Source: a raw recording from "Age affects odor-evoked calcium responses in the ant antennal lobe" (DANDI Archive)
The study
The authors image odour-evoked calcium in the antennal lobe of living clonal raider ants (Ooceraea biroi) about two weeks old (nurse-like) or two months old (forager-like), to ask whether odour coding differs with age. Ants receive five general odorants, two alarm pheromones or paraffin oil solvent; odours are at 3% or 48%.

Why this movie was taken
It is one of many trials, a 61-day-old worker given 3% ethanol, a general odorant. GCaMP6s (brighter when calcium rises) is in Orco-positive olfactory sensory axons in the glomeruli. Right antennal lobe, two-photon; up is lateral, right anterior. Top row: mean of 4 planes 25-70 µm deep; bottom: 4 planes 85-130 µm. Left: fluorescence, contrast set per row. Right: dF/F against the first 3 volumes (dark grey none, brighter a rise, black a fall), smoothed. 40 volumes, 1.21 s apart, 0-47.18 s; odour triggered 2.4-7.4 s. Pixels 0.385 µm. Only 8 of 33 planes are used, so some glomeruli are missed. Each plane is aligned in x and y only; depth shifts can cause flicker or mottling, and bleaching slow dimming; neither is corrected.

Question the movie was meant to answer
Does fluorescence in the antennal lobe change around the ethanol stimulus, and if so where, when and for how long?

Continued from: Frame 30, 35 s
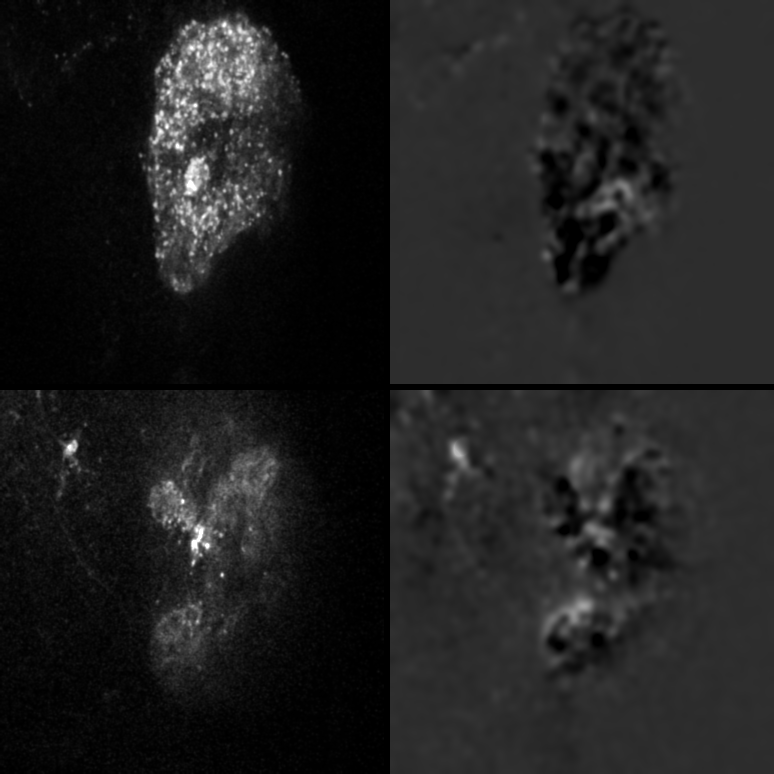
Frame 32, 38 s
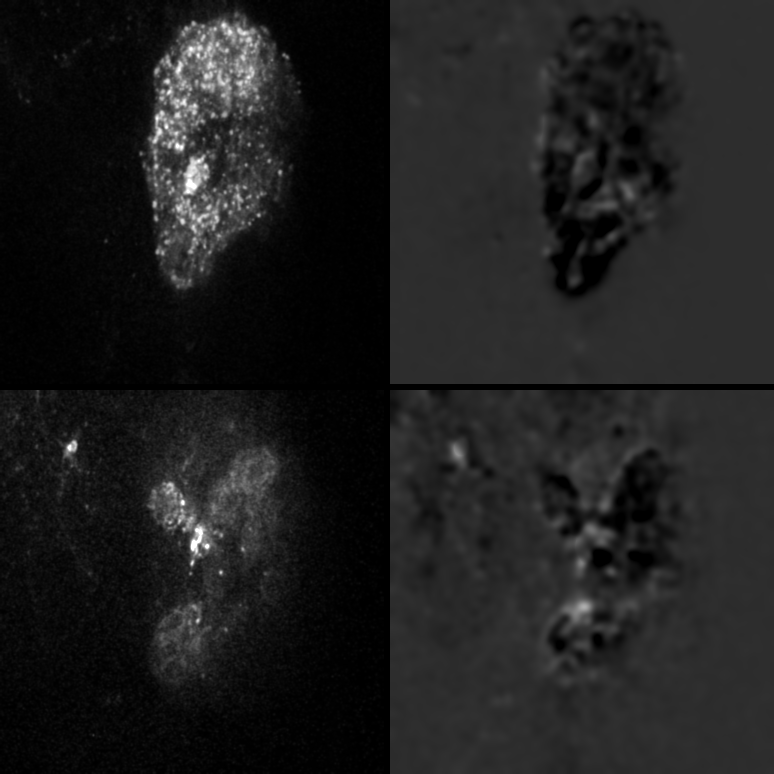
The sensory axons still show no convincing response to ethanol about 30 s after the odour window; instead, the lobe probably shifts in depth again. Little changes at 36 s, apart from a brief bright edge on the posterior cluster. By 38 s the anterolateral glomerulus falls almost throughout, to about 14% below baseline, the cluster darkens, and the strands between them fade. Reduced firing could lower calcium in these terminals, but other anatomy changes in the same volume: the arms of the branched posterior structure dim, and so does the beaded process posterior to the shallow neuropil.

The medial glomerulus does not join this fall. It looks large, extends further medially than at 27 s and shows a loop inside, with dark patches beside a bright lateral border, while its average stays near baseline. Separate glomeruli therefore change independently, which argues against one inhibition shared by their terminals. The shallow medial tip darkens abruptly around a narrow bright streak as its edge retracts laterally, which again suggests displaced axons.

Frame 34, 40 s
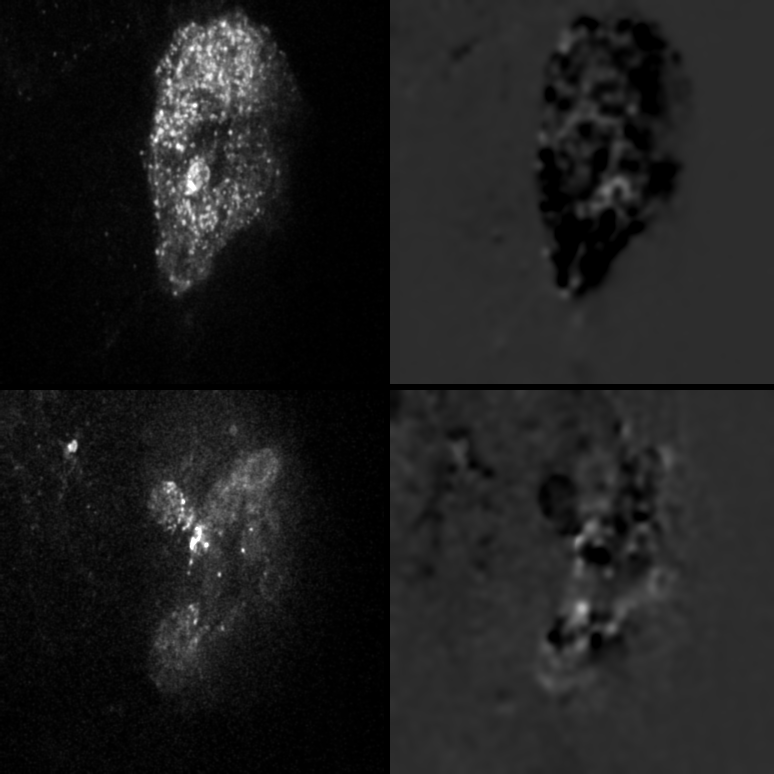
The sensory axons still show no convincing response to ethanol more than 32 s after the odour window, and the lobe probably moves twice. By 39 s the anterolateral glomerulus recovers its fall as a bright outer edge returns, and the medial glomerulus averages about 10% above baseline, its highest value so far. That rise is strongest along its lateral and medial borders, with dark patches between, and is mostly gone one volume later. Spontaneous input is possible, but displacement fits its uneven pattern better. At 40 s the medial glomerulus loses its loop, while the ring-shaped profile anterior to it becomes clear again, probably another glomerulus cut at this depth.

The posterior granular cluster changes differently at 40 s, its patchy fall becoming a nearly uniform dark disc. Lower resting calcium in its axons could do this, but its timing, alongside the returning profile, favours displacement, perhaps with some bleaching.

The shallow neuropil supports a shift: falls deepen abruptly even in its lateral part, the compact patch opens into a ring with a dimmer core, and the medial tip extends slightly medially. Bleaching would not redraw these outlines.

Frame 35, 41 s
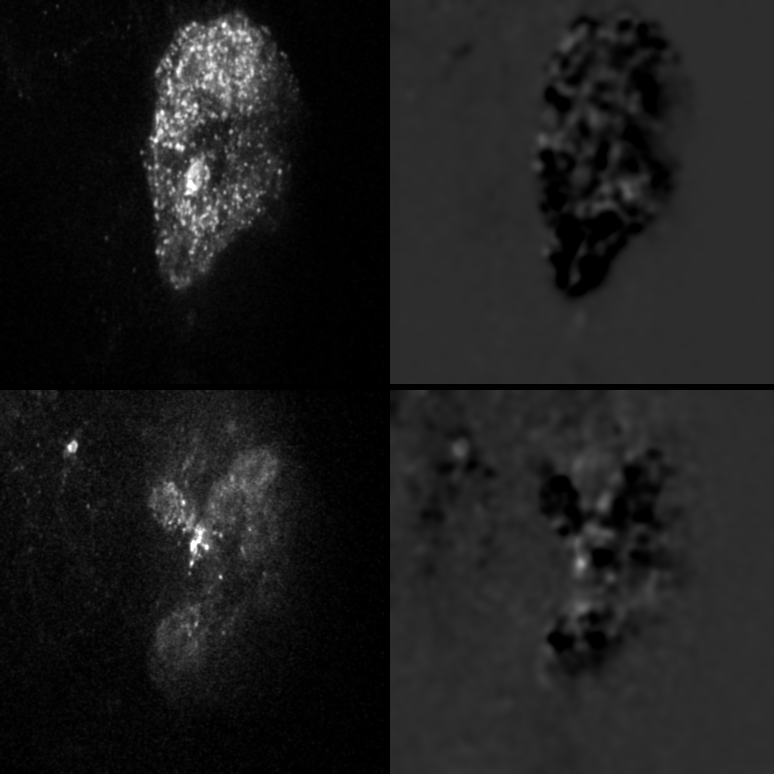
The sensory axons lose signal together in all three deep structures as the lobe probably shifts again, and there is still no convincing response to ethanol almost 34 s after the odour window. Within one volume the medial and anterolateral glomeruli go from about baseline to 12-13% below it, and the posterior granular cluster falls to about 24% below. This is as broad as the shared fall near 7 s, although no odour is being delivered, so such falls need not reflect inhibition by ethanol.

The anatomy changes at the same moment. The ring-shaped profile anterior to the medial glomerulus fades, just as the medial glomerulus loses its bright medial margin and its lateral spot, and the anterolateral glomerulus loses its bright outer edge. In the shallow neuropil, the compact patch fills in again and the medial tip retracts laterally, while falls ease slightly farther lateral, which bleaching cannot explain. Lower resting calcium in the cluster remains possible, but its neighbours change shape together, so displacement is likelier.

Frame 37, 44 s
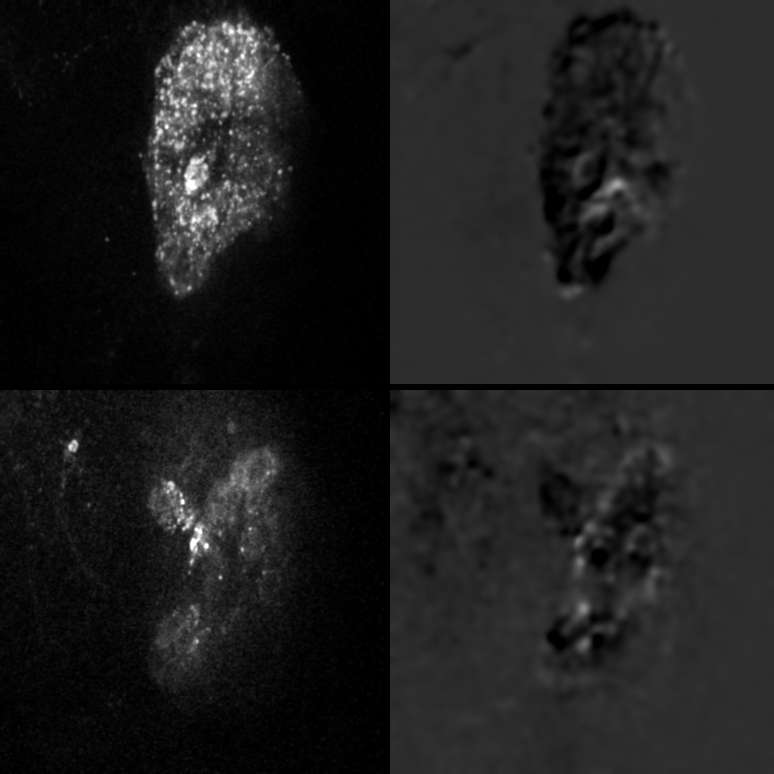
The lobe probably shifts back toward its baseline position in many places, and the sensory axons still show no convincing response to ethanol about 36 s after the odour window. The shallow neuropil's medial tip extends medially by 42 s, leaving a faint bright edge where it was dark at 41 s. By 44 s the fall across the medial part has shrunk by about half, while the lateral part changes little. Bleaching does not reverse, so much of the medial loss must have another cause, most simply displaced terminals; bleaching may still contribute to what remains laterally.

A bright streak medial and anterior to the compact patch strengthens over both volumes. Local calcium entry is possible, but the streak abuts dark bands and appears as nearby profiles change shape, so displacement is likelier.

The posterior granular cluster regains about a third of its fall by 42 s but stays some 16% low, so a lasting drop in its calcium cannot be excluded. The anterolateral glomerulus regains its rim and bright outer edge at 44 s, while the medial one stays patchy.

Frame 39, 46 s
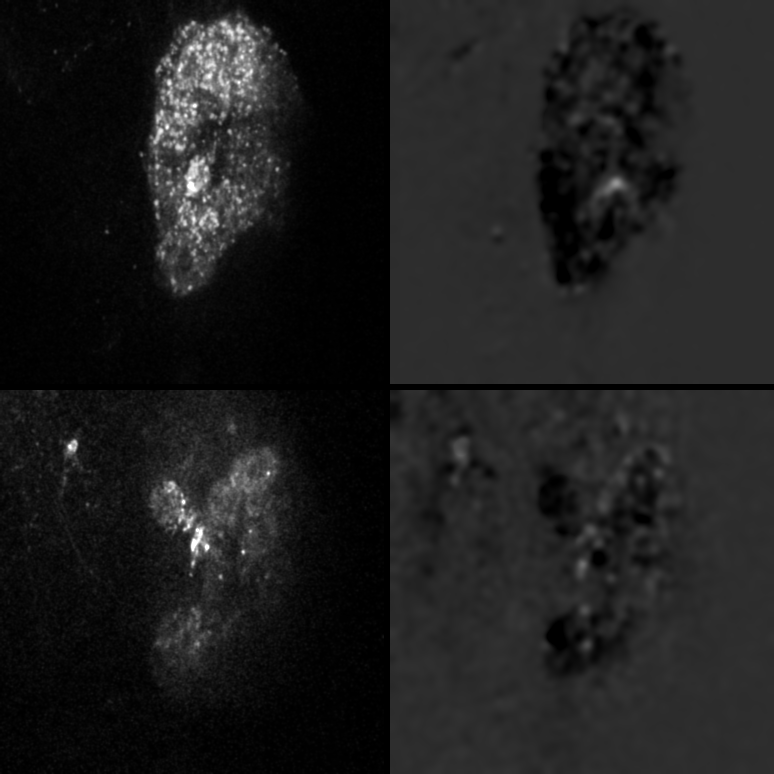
The lobe probably shifts in depth once more, and the sensory axons still show no convincing response to ethanol almost 39 s after the odour window. At 45 s the medial glomerulus falls from about 6 to 18% below baseline, mostly in its middle and medial parts. The anterolateral glomerulus keeps nearly the same average signal but loses contrast between rim and core, as tissue between it and the posterior granular cluster brightens slightly. By 46 s that tissue dims again. Redistribution without a net change fits displaced terminals better than changing input.

The medial glomerulus also loses its loop and looks more evenly filled at 46 s. The branched posterior structure brightens again after dimming at 44 s, and its long process stays faintly visible. The posterior cluster remains 17-18% low and becomes more uniformly dark at 46 s, so lasting suppression there cannot be excluded, although bleaching and displacement could also keep it dim.

In the shallow neuropil, broad streaks give way to mottled falls, consistent with displaced varicosities and possibly bleaching. The bright streak near the compact patch persists, so local calcium entry there cannot be excluded, although it began far too late to link to ethanol.

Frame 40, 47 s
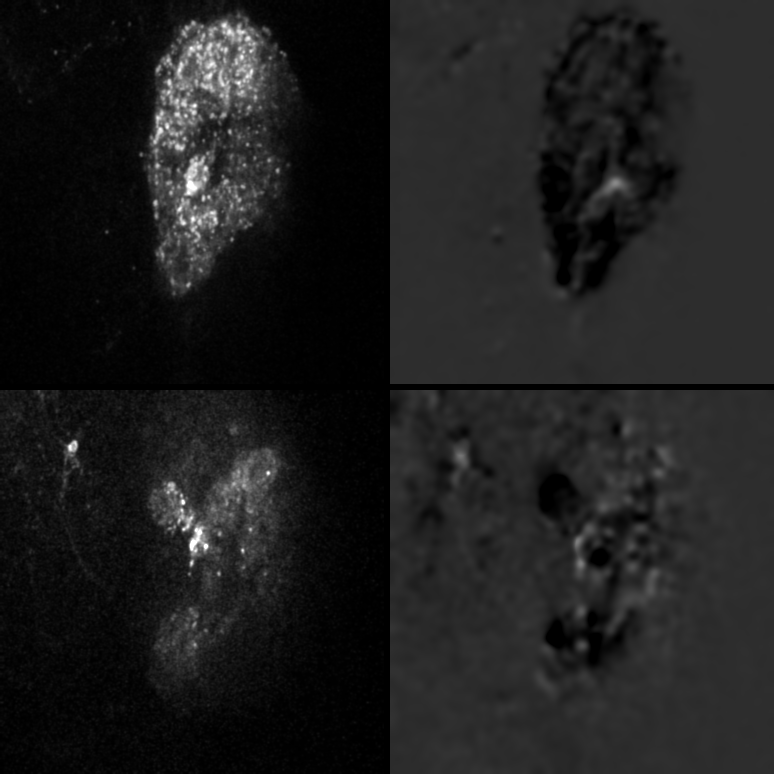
The lobe probably moves once more as the trial ends, and the sensory axons still show no convincing response to ethanol. The posterior granular cluster falls to about 22% below baseline while the anterolateral glomerulus returns to baseline and strands near it brighten, so the terminals share no common inhibition. The medial glomerulus stays low on average but recovers along its medial side, with dark patches along its anterior side, as a faint process emerges beside it; the branched posterior structure's arms also sharpen. In the shallow neuropil, falls smooth out laterally without easing on average but form streaks medially. Bleaching could contribute to the even lateral loss, but not alone to the streaks.

Across the trial, no glomerulus brightened as a whole and persistently with the odour. In these planes, 3% ethanol therefore evoked no detectable input in this old worker. Movement swings the deep glomeruli by 20-30%, enough to hide a weak response, and unsampled glomeruli might have responded. One trial also cannot show whether age matters.

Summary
Olfactory sensory neurons carry odour signals from the antenna into the glomeruli of the antennal lobe, where spikes let calcium into their terminals. GCaMP6s in these Orco-positive axons therefore reports input to the lobe, not its output. Before the odour (0-1 s), the shallow neuropil was densely labelled, and a few deeper structures stood out. From about 4 s the medial and anterolateral glomeruli and the posterior granular cluster lost signal. The medial glomerulus recovered briefly at 6 s, fell at 7 s and stayed low to about 13 s; falls returned near 19, 27 and 41 s without odour. The anterolateral glomerulus was almost back to baseline by 13 s, whereas the cluster mostly stayed 10-24% low to the end. The deep structures often changed out of step. Outlines changed too: a long, fine process stood out from 24 s, a branched structure was clearest at 30-36 s, and a ring-shaped profile came and went between 24 and 47 s. The lobe probably moved repeatedly in depth. Shallow falls accumulated to about 15% at 40 s, then partly eased by 44 s, so bleaching alone cannot explain them.

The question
The movie answers this partly. Fluorescence changed around the stimulus, but no glomerulus at either depth showed a whole, lasting rise during 2.4-7.4 s or afterwards. The main change was a fall shared by three deep structures, about 20% in each at 7 s and deepest in the medial part of the medial glomerulus (about 30-40% at 7-11 s). The medial glomerulus's shape changed as it fell, and the shared fall returned at 41 s without odour, so movement is likelier than suppression by ethanol. In a second 3% ethanol trial of this ant, the lobe also shifted soon after the trigger and far more at 7-10 s, so the ant may react to the stimulus by moving. Later bright regions were local or brief, including a rise of about 10% in the medial glomerulus at 39 s, and came long after the odour. A weak response hidden by movement, real suppression (notably in the cluster, which never fully recovered) or a response in unsampled glomeruli remains possible.

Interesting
1. The deep structures differ in texture: the posterior cluster is coarsely punctate, the medial glomerulus diffuse. Their axons may form different-sized varicosities or belong to different receptor-neuron classes. The difference is clear, its cause uncertain. High-resolution stacks with a synaptic marker and single-axon labelling would test it.

2. A branched structure posterior to the lobe shows a bright core, several arms and a long process beside them (clearest at 31 s). It could be a labelled neuron, a stray sensory axon or autofluorescent tissue such as trachea. I am unsure which. Imaging unlabelled siblings, then tracing it in fixed brains stained for GCaMP and Orco, would help.

3. The shallow compact patch stays brighter than its surroundings throughout, despite changes in outline. It may hold denser axons, more indicator or higher resting calcium. The brightness is clear, the cause not. A calcium-insensitive co-label, anatomical staining and silencing antennal input would separate these.

